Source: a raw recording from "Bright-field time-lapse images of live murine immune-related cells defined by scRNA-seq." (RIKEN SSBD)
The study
The depositors filmed single live mouse cells in bright field, then isolated each with an automated cell picker and profiled it by single-cell RNA sequencing, which gave its type. One set covers three cell lines (T cell, leukemia, hematopoietic progenitor); another covers primary blood CD4+ T, CD8+ T and B cells.

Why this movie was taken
It is one recording of many in a collection linking label-free movies to sequencing-defined cell types, not chosen for an event. The target was typed as leukemia cell line; the three lines were apparently imaged as a mixture (inferred from the file name). No treatment or control is recorded. Greyscale transmitted light, one focal plane, 20x objective; brightness is optical contrast and depends on focus, not a reporter. 30 frames, 1 min apart, 0 to 29 min. The field is a 32 x 32 µm crop, enlarged 4x to 0.08 µm per pixel, with fixed contrast. The crop appears re-centred on the target each frame, so travel across the dish cannot be read and neighbours may shift. The target is not marked; any other cell is of unknown type.

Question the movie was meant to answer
What do the shape, outline and internal texture of this live cell look like over 29 min, and do they change?

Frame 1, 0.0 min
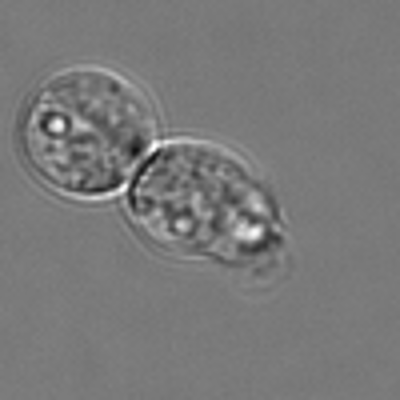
Two suspension-grown blood cells lie pressed together, one round and about 10 µm across, the other drawn out to roughly 13 µm. The elongated cell sits at the centre of the crop, so it is probably the target typed as a leukemia line; its partner's type is unknown. Without a label, contrast comes from refractive index and focus: the mottled interior reflects nucleus, organelles and granules together, and the nuclear boundary can't be traced with confidence.

Such cells normally stay rounded through cortical actomyosin tension, and can break that symmetry by polarising, with protrusion at one end and contraction at the other. The recording asks whether shape and texture hold steady or change over 29 minutes, with no known stimulus.

At the start, the target is already polarised. Its broad end meets the neighbour along a short, curved contact, while the opposite end narrows, holds strongly refractile bodies (vesicles, lipid droplets or granules are possible), and carries a faint, thin-walled protrusion. That could be a bleb, a lamella or a trailing uropod; one frame can't say which. The round partner keeps a smooth outline and one bright, vesicle-like inclusion. The pair could be adherent neighbours or recently divided sisters; no cytokinetic bridge is evident. Both outlines look intact, suggesting live cells.

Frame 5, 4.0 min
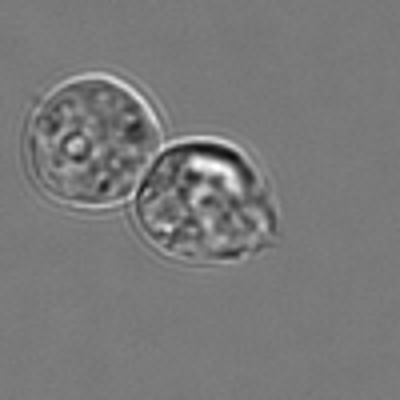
The target is remodelling its surface continuously, rounding up and re-extending within single minutes while staying attached to its neighbour. At 1 min it shortened to a teardrop with a smooth, organelle-poor lobe, which resembles a bleb: membrane pushed out by cortical pressure before actin refills it. By 2 min it was nearly round with a thick refractile crescent along one side. At 3 min it stretched again and bore thin, pointed processes at its free end; these have mostly withdrawn by 4 min, leaving a blunt tip.

Repeated actomyosin contraction and protrusion probably drives this, though one-minute sampling can miss whole blebs. The crescents and bright patches may partly be tilted or out-of-focus surface. The polarity I noted at the start is therefore unstable, and its bright free-end bodies were probably not a lasting granule cluster.

The partner stays nearly round; its vesicle-like inclusion shifts inward, by transport or cell rotation. The contrast suggests the target's activity is its own rather than a disturbance shared by both cells.

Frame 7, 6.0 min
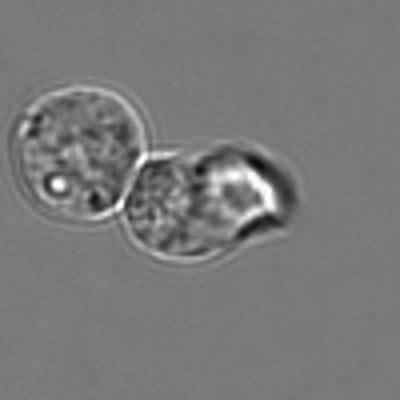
The target is pushing a protrusion out of its free end and rapidly rebuilding it, while the end against the neighbour stays anchored. By 5 min the cell had lengthened from about 12 to 14 µm and tapered to a thin point. By 6 min that tip had become a broad, thick-rimmed cap set off by a shallow waist. Fine granular texture fills the contact half and coarser, refractile structure the cap. Such fast broadening suggests actin-driven ruffling, with folds rising out of focus; the angular, creased margin fits a smooth pressure-driven bleb less well. Rear contraction may help by squeezing cytoplasm forward.

I called the polarity unstable; the shape is, but the free end has repeatedly been the active pole, so contact may bias where the cortex protrudes.

The contact keeps its length, about 4.5 µm, but straightens by 6 min, possibly because pressure or tension in the two cells has become more equal. The partner remains round, and its vesicle-like inclusion moves back toward the periphery.

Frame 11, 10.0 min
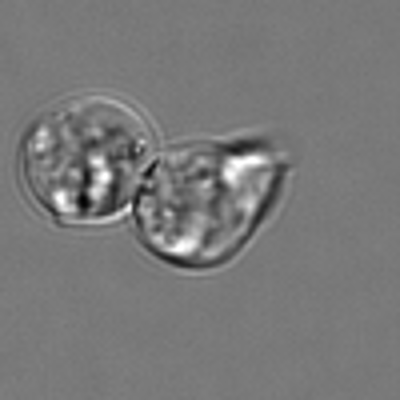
The target keeps its attachment to the neighbour while its free end repeatedly protrudes and is pulled into new shapes, so the active pole persists but its direction doesn't. At 7 min the broad cap collapsed into a creased, pointed tip; by 8 min the cell had a smooth curved front with a thin hooked process at one corner. By 9 min the end was blunt and angular, and by 10 min one corner was drawn into a wedge pointing the other way, along a nearly straight margin. Taut edges between corners suggest local adhesion or cortical tension stretching a thin, folded lamella, probably with alternating actin growth and contraction. Cell rotation could contribute to the apparent swing.

The contact stays about 4–4.6 µm long, though a dark wedge at 10 min might mark a slight gap or tilt.

The partner is less quiet than I suggested: its bright inclusion, probably the same one, shifted to the contact side by 7 min, then large refractile patches and a small marginal step appeared at 10 min. Rolling or its own surface folding could explain this.

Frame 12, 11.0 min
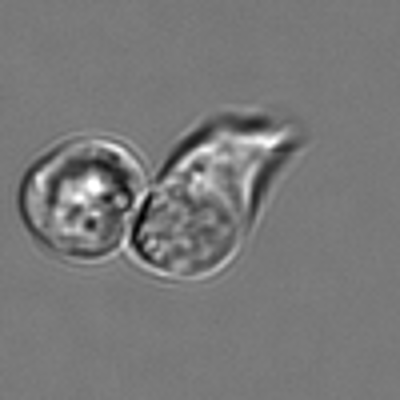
The target has consolidated its free-end wedge into one long, tapered protrusion, stretching from roughly 13 to 15-16 µm in a minute. The protrusion points the same general way as at 10 min, so this time the cell extended an existing corner instead of choosing a new one. A rounded, finely granular body stays against the neighbour, while the protrusion looks smoother, with steep, refractile flanks and a faint curved boundary at its base. That boundary may be the nucleus or the edge of the packed organelles, which would leave mainly cytoplasm and actin in front. The concave flank suggests tension between body and tip, probably from actin-driven extension with cortical contraction behind it; local adhesion at the tip is possible.

The contact remains about 5 µm long and nearly straight. Its dark edge is now continuous, so the wedge at 10 min was more likely surface tilt than separation.

The partner has lost its marginal step and shows a granular centre inside a clearer rim, with a vesicle-like body near the contact. Reorganisation, rolling or a focus change could explain this.

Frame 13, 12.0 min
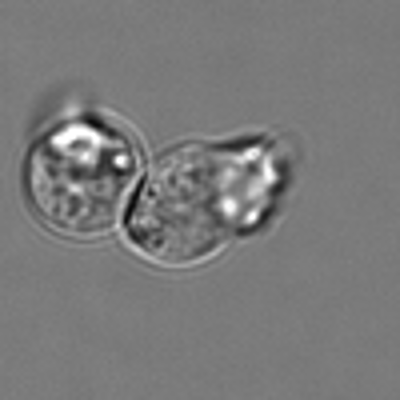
The target has pulled its long protrusion back within a minute, shortening from roughly 16 to 14 µm and gathering the free end into a broad, lumpy cap behind a shallow waist, much as at 6 min. "Consolidated" was therefore too strong at 11 min: if the tip had adhered, the hold was brief. Actomyosin contraction probably reels in the tip faster than actin can sustain it, leaving excess membrane folded. The cap's bright spots may be those folds, ruffles or vesicles lifted out of focus.

The finely granular body keeps its rounded form against the neighbour, so the remodelling stays concentrated in the cap. The contact remains about 5 µm long with a continuous dark edge, showing that the retraction didn't pull the cells apart.

The partner now carries a faint, blurred projection on its free margin, off to one side of the pair's axis, above a large refractile patch, while its vesicle-like body stays near the contact. This strengthens the case for its own surface protrusion, probably out of focus, although rolling could have exposed an existing fold.

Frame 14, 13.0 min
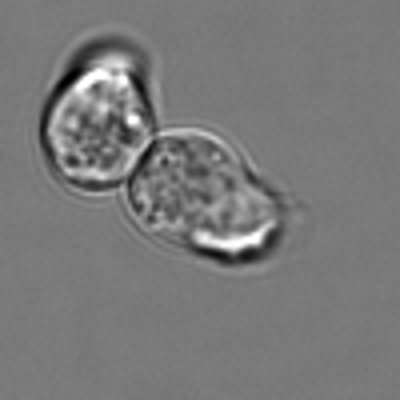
The partner has now clearly broken its round symmetry. In one minute it stretched from about 10 to 12 µm, tapering into a blurred cap where the faint projection stood at 12 min. The cap points sideways, roughly at right angles to the line joining the two cells, not straight away from the target. Its vesicle-like body stays beside the contact, so a real protrusion, probably rising out of focus, now fits better than rolling. My 4 min view that surface activity belonged to the target alone no longer holds.

The target stays about 14 µm long but swings its free end by roughly 40°. The contact turns much less, about 10°, so pair rotation explains only part of this; uneven cortical contraction probably redirects the rest. The cap's bright spots give way to one refractile crescent along a flank, which favours transient membrane folds over lasting vesicles. Granular texture reaches further into the cap, and a faint, thin process may extend from its tip.

The contact holds at about 4.5 µm, so adhesion withstands both cells' reshaping.

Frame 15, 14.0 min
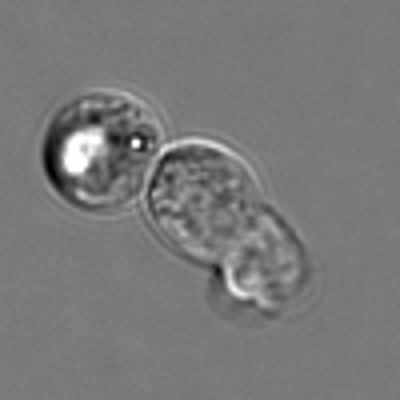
The partner has lost its protrusion within a minute, returning from about 12 µm long to a nearly round 9.5 µm. Its cortex probably pulled the cap back in. A large refractile patch now lies over the side away from the target, roughly 100° round the cell from where the cap stood, so it is more likely a newly tilted or bulging surface than the old cap seen end-on. The vesicle-like body keeps the same place beside the contact, which argues against simple rolling.

The target has lengthened to about 15-16 µm and divided into a rounded body and a broad cap joined by a waist roughly 6 µm wide. Granular texture now fills the cap, suggesting that organelle-bearing cytoplasm flows through the waist instead of membrane merely folding there. A band of cortical contraction probably makes the neck. Because similar waists appeared and relaxed earlier, this looks more like shape remodelling than cytokinesis. A faint veil beside the neck may be an out-of-focus lamella or bleb.

The contact persists at about 5 µm and bows slightly into the partner, possibly because the target's body is stiffer.

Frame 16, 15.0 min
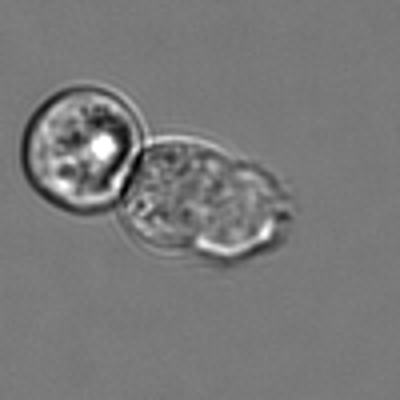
The target is relaxing its neck, and the two lobes are merging back into one continuous cell. Over this minute it shortened from about 16 to 14 µm, the waist widened from roughly 6 to 7 µm, and granular texture now runs through it almost evenly. The contractile band has probably slackened, which further weakens cytokinesis as an explanation. The free end swung by about 20° while the pair's axis barely turned, so the cell bent. A refractile, angular fold now lines one flank of the cap, and a small ragged tip remains active.

The partner is round, about 10 µm across, and has lost the large patch on its far side. No protrusion remains in view, consistent with cortical recoil. Its darker rim and larger bright body near the contact could reflect a height change, so vesicle growth can't be inferred.

The contact, still about 5 µm, has straightened, so my stiffness explanation for its bowing is doubtful; shifting tension or tilt fits better.

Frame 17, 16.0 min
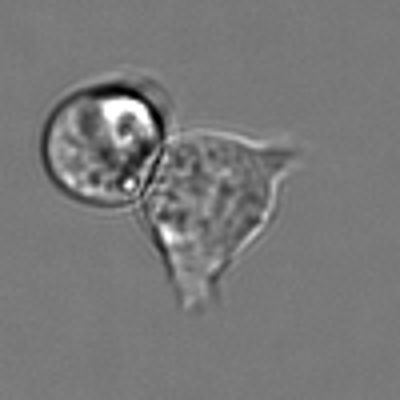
The target has stopped acting along one axis and now pulls its free side into two arms, turning from an elongated cell into a roughly triangular one. A thin spike and a blunt stalk about 2-3 µm wide point roughly 100° apart, their tips about 15 µm from each other. Competing actin-rich fronts probably extend from separate cortical sites, with contraction or tip adhesion tensing the margin between them. The waist is gone, and fine granular texture fills the body, so its contents are shared again. The outline area stays close to that of the neighbouring minutes, about 5% above 15 min and below the necked cell at 14 min, so the cell has redistributed its edge and there is no sign that it flattened.

The partner stays round, near 9.5 µm, but a large refractile patch now lies beneath its margin next to one end of the contact, with a faint veil outside. This could be a new out-of-focus bulge. Only a small bright body remains by the other end, so my tracking of one lasting vesicle is doubtful; the larger body at 15 min may have been partly surface lensing.

The contact measures about 5 µm, within its earlier range, so adhesion survives the reshaping.

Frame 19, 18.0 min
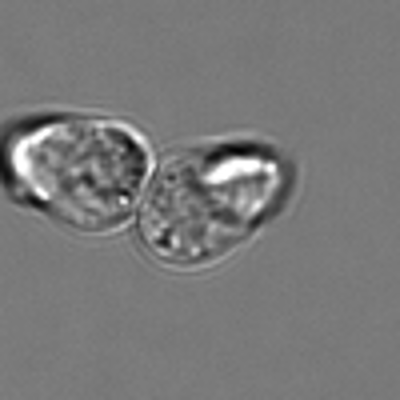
The target has abandoned both arms and rebuilt a single front, while the partner has polarised again, so both cells now protrude away from their shared contact. By 17 min the target had rounded up, with its stalk reduced to a smooth, blunt lobe and a small ragged tuft at its free margin. By 18 min the lobe had gone and a broad, strongly refractile cap faced away from the neighbour, with the cell about 13 µm long. Contraction probably reclaimed the competing arms before actin assembly concentrated at one site; the cap probably rises out of focus.

The partner extended to at least 14 µm with a sharp point by 17 min. By 18 min that point had broadened into a cap, much as the target's did at 5-6 min; the cap touches the edge of the crop about 12 µm from the contact, so it probably shortened, but its end can't be fixed. Contact may bias both cells to protrude opposite it, though two cells can't establish this, and the partner's cap at 13 min pointed sideways.

The contact remains about 4-5 µm long. The partner's small bright body stays beside one end of it throughout, so at least this inclusion is probably a real granule or droplet, tempering my 16 min doubt.

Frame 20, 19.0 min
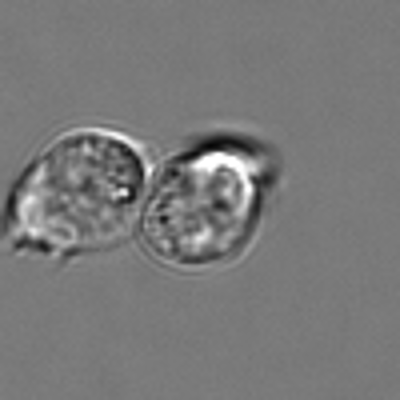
The target is taking back its broad cap and rounding up, while the partner keeps protruding but moves its active front sideways. In one minute the target's main body shortens from about 13 to 10-11 µm. The free end becomes smoothly curved beneath a thick refractile crescent, with only a small, blurred nub outside it. Granular and mottled texture now reaches the crescent, so cortical contraction probably pulled the cap's membrane in and mixed its contents with the body. The crescent is probably steep or folded surface, and the nub a cap remnant or new bleb out of focus.

The partner's smooth cap gives way to a slanted, ragged margin with short, thin processes, displaced to one side of its free end. That suggests actin-rich folds or spikes, possibly touching the dish. Its small bright body stays near the contact, so whole-cell rolling is a poor explanation.

The contact persists at about 4-5 µm. The two cells now differ in phase, so adhesion doesn't synchronise their cycles tightly.

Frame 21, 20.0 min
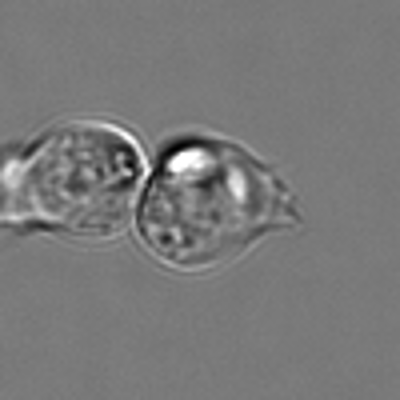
Both cells are extending away from their shared contact again, so the target's rounding lasted about a minute. It has lengthened from 10-11 to about 13 µm, with its free side drawn into a cone that ends in a small, creased tip. The tip lies some 25-30° from the nub seen at 19 min, so actin assembly probably restarted at a neighbouring cortical site. Whole-cell rotation is unlikely, since the largest refractile patch shifted the opposite way, toward the contact. The thick crescent has split into this patch and a smaller one at the cone's base, probably because extension used up some of the folded surface.

The partner has replaced its ragged margin with a broad extension beyond a waist about 5 µm wide; the cell is at least 12 µm long, but its end leaves the crop. Its small bright body moved about 2 µm along the contact side, perhaps with flowing cytoplasm.

The contact stays about 4-5 µm long but bows into the partner, as at 14 min, so tension across it probably fluctuates.

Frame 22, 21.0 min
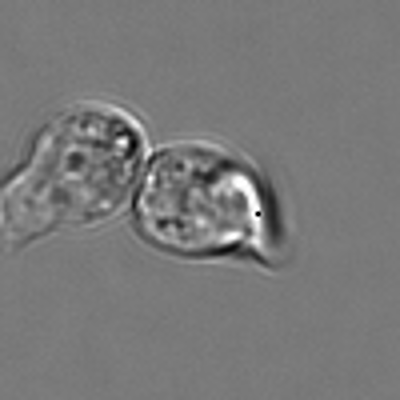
The target is remodelling its existing protrusion instead of lengthening: it stays about 13 µm long while its small creased cone becomes a broad, hooked front. The tip swings about 30°, well beyond the roughly 10° turn of the pair's axis, so uneven cortical contraction or actin assembly probably bends the free end. A steep refractile crescent now backs this front, and the large patch near the contact has given way to granular texture. A dark granule cluster stays on the same side of the body, making rolling unlikely; the patches are more probably tilted or folded surface. Since they relocated without elongation, my 20 min idea that extension used up the fold looks doubtful.

The partner bends its extension by some 30-40°, and granular texture reaches further into it, suggesting that cytoplasm followed the protrusion. A round, dark-centred structure has come into view in its body, possibly a nucleolus or vacuole. Its bright body stays beside the contact, which holds at about 4.5-5 µm and bows less.

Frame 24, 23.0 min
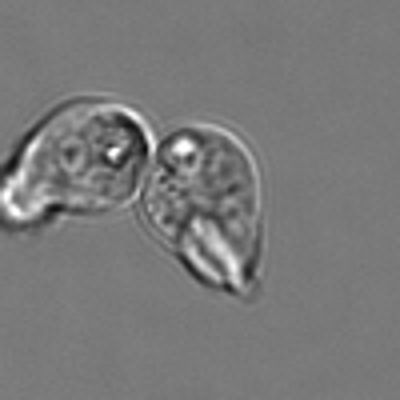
The target is swinging its front sideways, so it no longer protrudes directly away from its neighbour. It lengthened from about 13 to 14.5 µm, mostly by 22 min, while its free end turned roughly 30° and the pair's axis barely moved. Dark granules keep to the contact side, so uneven cortical contraction fits better than rolling. At 22 min a smooth, organelle-poor zone lay beneath the free flank and a small blunt nub capped the tip; by 23 min texture had filled that zone, as when cytoplasm refills a bleb. Two refractile ridges now converge on the tip, probably membrane pleated under tension. A bright, dark-rimmed body newly visible near the contact could be a vacuole or a surface bulge.

The partner narrowed to a taper, then gathered its end into a refractile, hooked cap. Its bright body and dark-centred structure both persist, so they are probably internal.

The contact holds at about 4 µm, but the target's oblique front weakens my idea that contact directs protrusion straight opposite.

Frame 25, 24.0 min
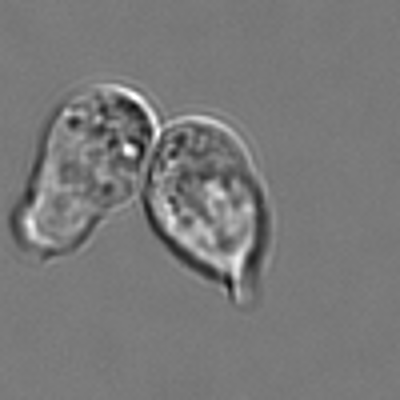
The target keeps its front pointing the same way but concentrates it into a narrow stalk, about 2 µm wide and 3 µm long, on a smooth, lemon-shaped body. The cell lengthens slightly, from about 14.5 to 15.5 µm, so cortical contraction probably rounds the body while actin or brief tip adhesion holds the stalk out. The paired ridges have gone and coarse mottling fills their place, consistent with pleats that unfolded. The bright, dark-rimmed body near the contact has also vanished, favouring a transient surface bulge over a vacuole.

The partner replaces its hooked cap with a smooth, blunt lobe about 5 µm wide, swung roughly 30°. Dark granules stay mostly in the contact half, so the lobe probably filled first with organelle-poor cytoplasm. Its bright body remains beside the contact, but I can't follow the dark-centred structure, so calling it internal was premature.

The contact holds at about 4-5 µm. Both fronts now lean to the same side of the pair, further weakening a strictly opposite-contact bias.

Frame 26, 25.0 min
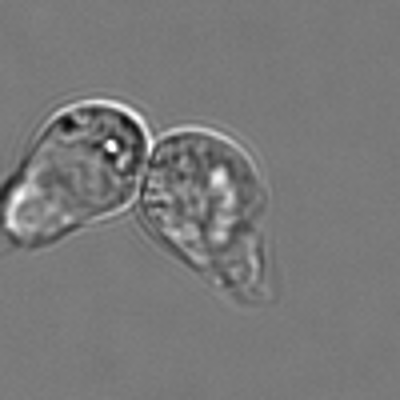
The target is filling its narrow stalk and broadening it into a wedge without lengthening: the cell stays about 15.5 µm long while the stalk widens from roughly 2 to 4-5 µm at its base. Granular texture now reaches almost to the tip, so cytoplasm probably flowed in as the constriction behind it relaxed. The thick refractile flanks have thinned and a faint, clear margin fringes the tip, suggesting a flatter, perhaps spreading lamella, although a small height change could look similar. The unchanged length and direction make brief tip adhesion possible.

The partner's lobe swings about 20° opposite to a slight turn of the pair's axis, so the cell bent. A refractile crescent still backs its end, which now touches the crop edge. The bright body shifts about 1.5 µm from the contact beside a second, elongated one, while a smoother zone fills the cell's middle, possibly the nucleus displacing granules.

The contact persists at about 4-5 µm.

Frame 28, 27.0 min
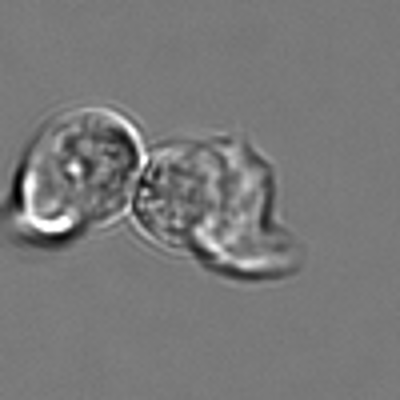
The target turns its wedge into a broad, ruffling front that again faces away from its neighbour, then folds it. By 26 min the front has swung about 30° while the pair's axis turned less than 10°. The cell is about 16 µm long, evenly granular, and fringed by a faint ragged veil, supporting the thin lamella I suspected. Such a swing weakens my idea that the tip was held by adhesion.

By 27 min the length has hardly changed, but granules sit mostly in a rounded body by the contact. The front has split into a pointed corner and a curled lobe some 10-11 µm apart, joined by a taut, concave edge. Actin assembly at two sites, with contraction between them, probably lifts and pleats the membrane.

The partner draws its lobe back, leaving a blunter cell about 11 µm long with a strong crescent at its free corner. Its bright body drifts from about 3 to 5 µm from the contact, by cytoplasmic flow, transport or partial rolling.

The contact holds at about 4-4.5 µm.

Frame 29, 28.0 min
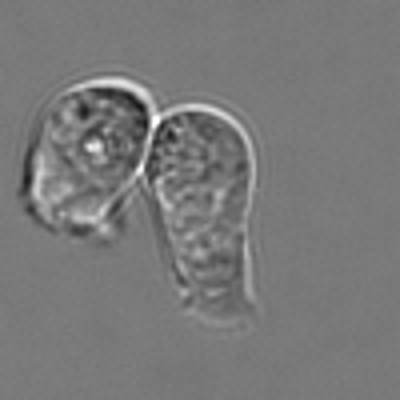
The target has replaced its split, folded front with one broad, straight protrusion. It is now about 18 µm long, the longest so far, with a rounded body narrowing to a column 5-6 µm wide. The protrusion swung about 50° while the contact kept its orientation, so the cell bent and now extends nearly parallel to the contact. That further undermines a simple opposite-contact bias.

Fine granular texture fills most of the column, stopping short of a thin, clear fringe. Cytoplasm probably followed an actin-rich lamella that excludes organelles, while cortical tension straightened the flanks and unfolded the pleats. Leukemic lymphoid cells elsewhere form similar "hand-mirror" shapes, but without readable travel I can't tell whether this handle leads or trails.

The partner's strong crescent has become a flatter, ragged margin with a small blurred knob, probably a spreading, ruffling front; a slight height change could also soften it. Its bright body returns about 1 µm toward the contact, so its drift is not one-way. The contact still measures about 4.5 µm.

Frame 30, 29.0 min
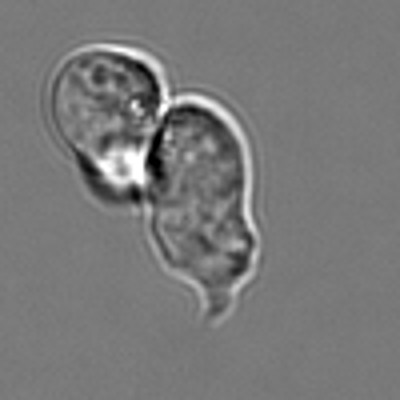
The target holds its long axis but remodels the handle: at about 18 µm long, its column swells from roughly 6 to 8 µm wide, while the broad clear front shrinks to a stub about 2-3 µm wide. Granular texture looks coarser and ends at the stub's base, about 15 µm from the opposite pole, roughly as far as it reached at 28 min. The organelles therefore haven't advanced; the cortex has more probably closed in around the thin front while the column broadened behind it.

The partner has withdrawn its ragged margin and gathered one intensely refractile cap beside the target's flank, probably a steep bulge or fold. Thicker rims on both cells suggest a focus or height change, which could exaggerate the column's width and coarsen its texture. The partner's bright body moves to about 2-3 µm from the contact.

The apposed boundary now measures about 7 µm, beyond its usual 4-5 µm. Contact may be spreading, but the cap could simply overlap the target.

Over 29 minutes, both cells kept reshaping with intact outlines and without separating; neither visibly divided or lysed.

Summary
The target, probably the central leukemia-line cell, behaves as an anchored, restless polariser: one side stays attached to a neighbour while the free cortex repeatedly protrudes and retracts. Actin assembly probably pushes out lamellae and spikes, and actomyosin contraction bends, necks and reclaims them; neither was labelled. Starting about 13 µm long, it nearly rounded at 2 min, extended to 15-16 µm at 11 min and gathered its tip into a cap at 12 min. It formed a waist at 14 min that relaxed by 15 min without division, two arms at 16 min, one cap at 18 min and a pleated taper at 23 min. It ended as an 18 µm cell with a granular column and a narrow stub (28-29 min). The partner, mostly round at first, protruded clearly and sideways at 13 min, recoiled, and cycled from 17 min. Their contact stayed about 4-5 µm long until an apparent widening to 7 µm at 29 min. Both outlines remained intact.

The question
The movie answers this partly. Shape and outline are answered clearly, provided the central cell is the target; the crop stays centred on it, which supports that. Both change minute by minute, from a tapered oval (0 min) to a lumpy cap (12 min), a refractile cap (18 min), a pleated taper (23 min) and a long, stubbed body (29 min). Internal texture is answered less well. Fine granularity persists and extends into the column by the end, but bright patches come and go with surface tilt, folding and focus, and the nucleus can't be delimited. The movie can't show whether these traits distinguish leukemia cells, because the partner is untyped and behaves similarly later. Of three other leukemia-typed recordings in the set, two also polarised repeatedly and one stayed near-round with small tufts, while the single T-line and progenitor-line cells examined stayed compact; that is too few for a type difference.

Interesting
1. The partner's clear protrusive activity begins around 13 min, well after the target's. Contact signalling, settling onto the dish or independent timing could explain it. Confidence is high that its behaviour changed, low on the cause. Compare isolated and paired cells of known type, with calcium and actin reporters.

2. The contact survives repeated bending and retraction, while obvious protrusions arise from free cortex. Adhesion may locally suppress protrusion, the contact pole may be uropod-like, as T cells in other work touch targets preferentially through the uropod (PMC2965768), or the cells may be recently divided sisters. A living neighbour isn't required for polarity: two other leukemia-typed cells polarised without a full-sized partner, often opposite a small dark knob or attached body. Confidence is high on persistence, low on mechanism. Block candidate adhesion molecules, image actin, myosin and uropod markers at the contact, and trace pairs back through division.

3. Clear protrusions sometimes fill with granular texture within about a minute (22-23 and 24-25 min). Cytoplasm may follow an actin front or refill a bleb; modelled blebs expand in 10-30 s and retract in 1-2 min (PMC4632591), too fast to resolve here. Confidence is moderate, since focus also alters texture. Use fast volumetric imaging of membrane, F-actin and organelles, with Arp2/3 or ROCK inhibition to separate the two routes.

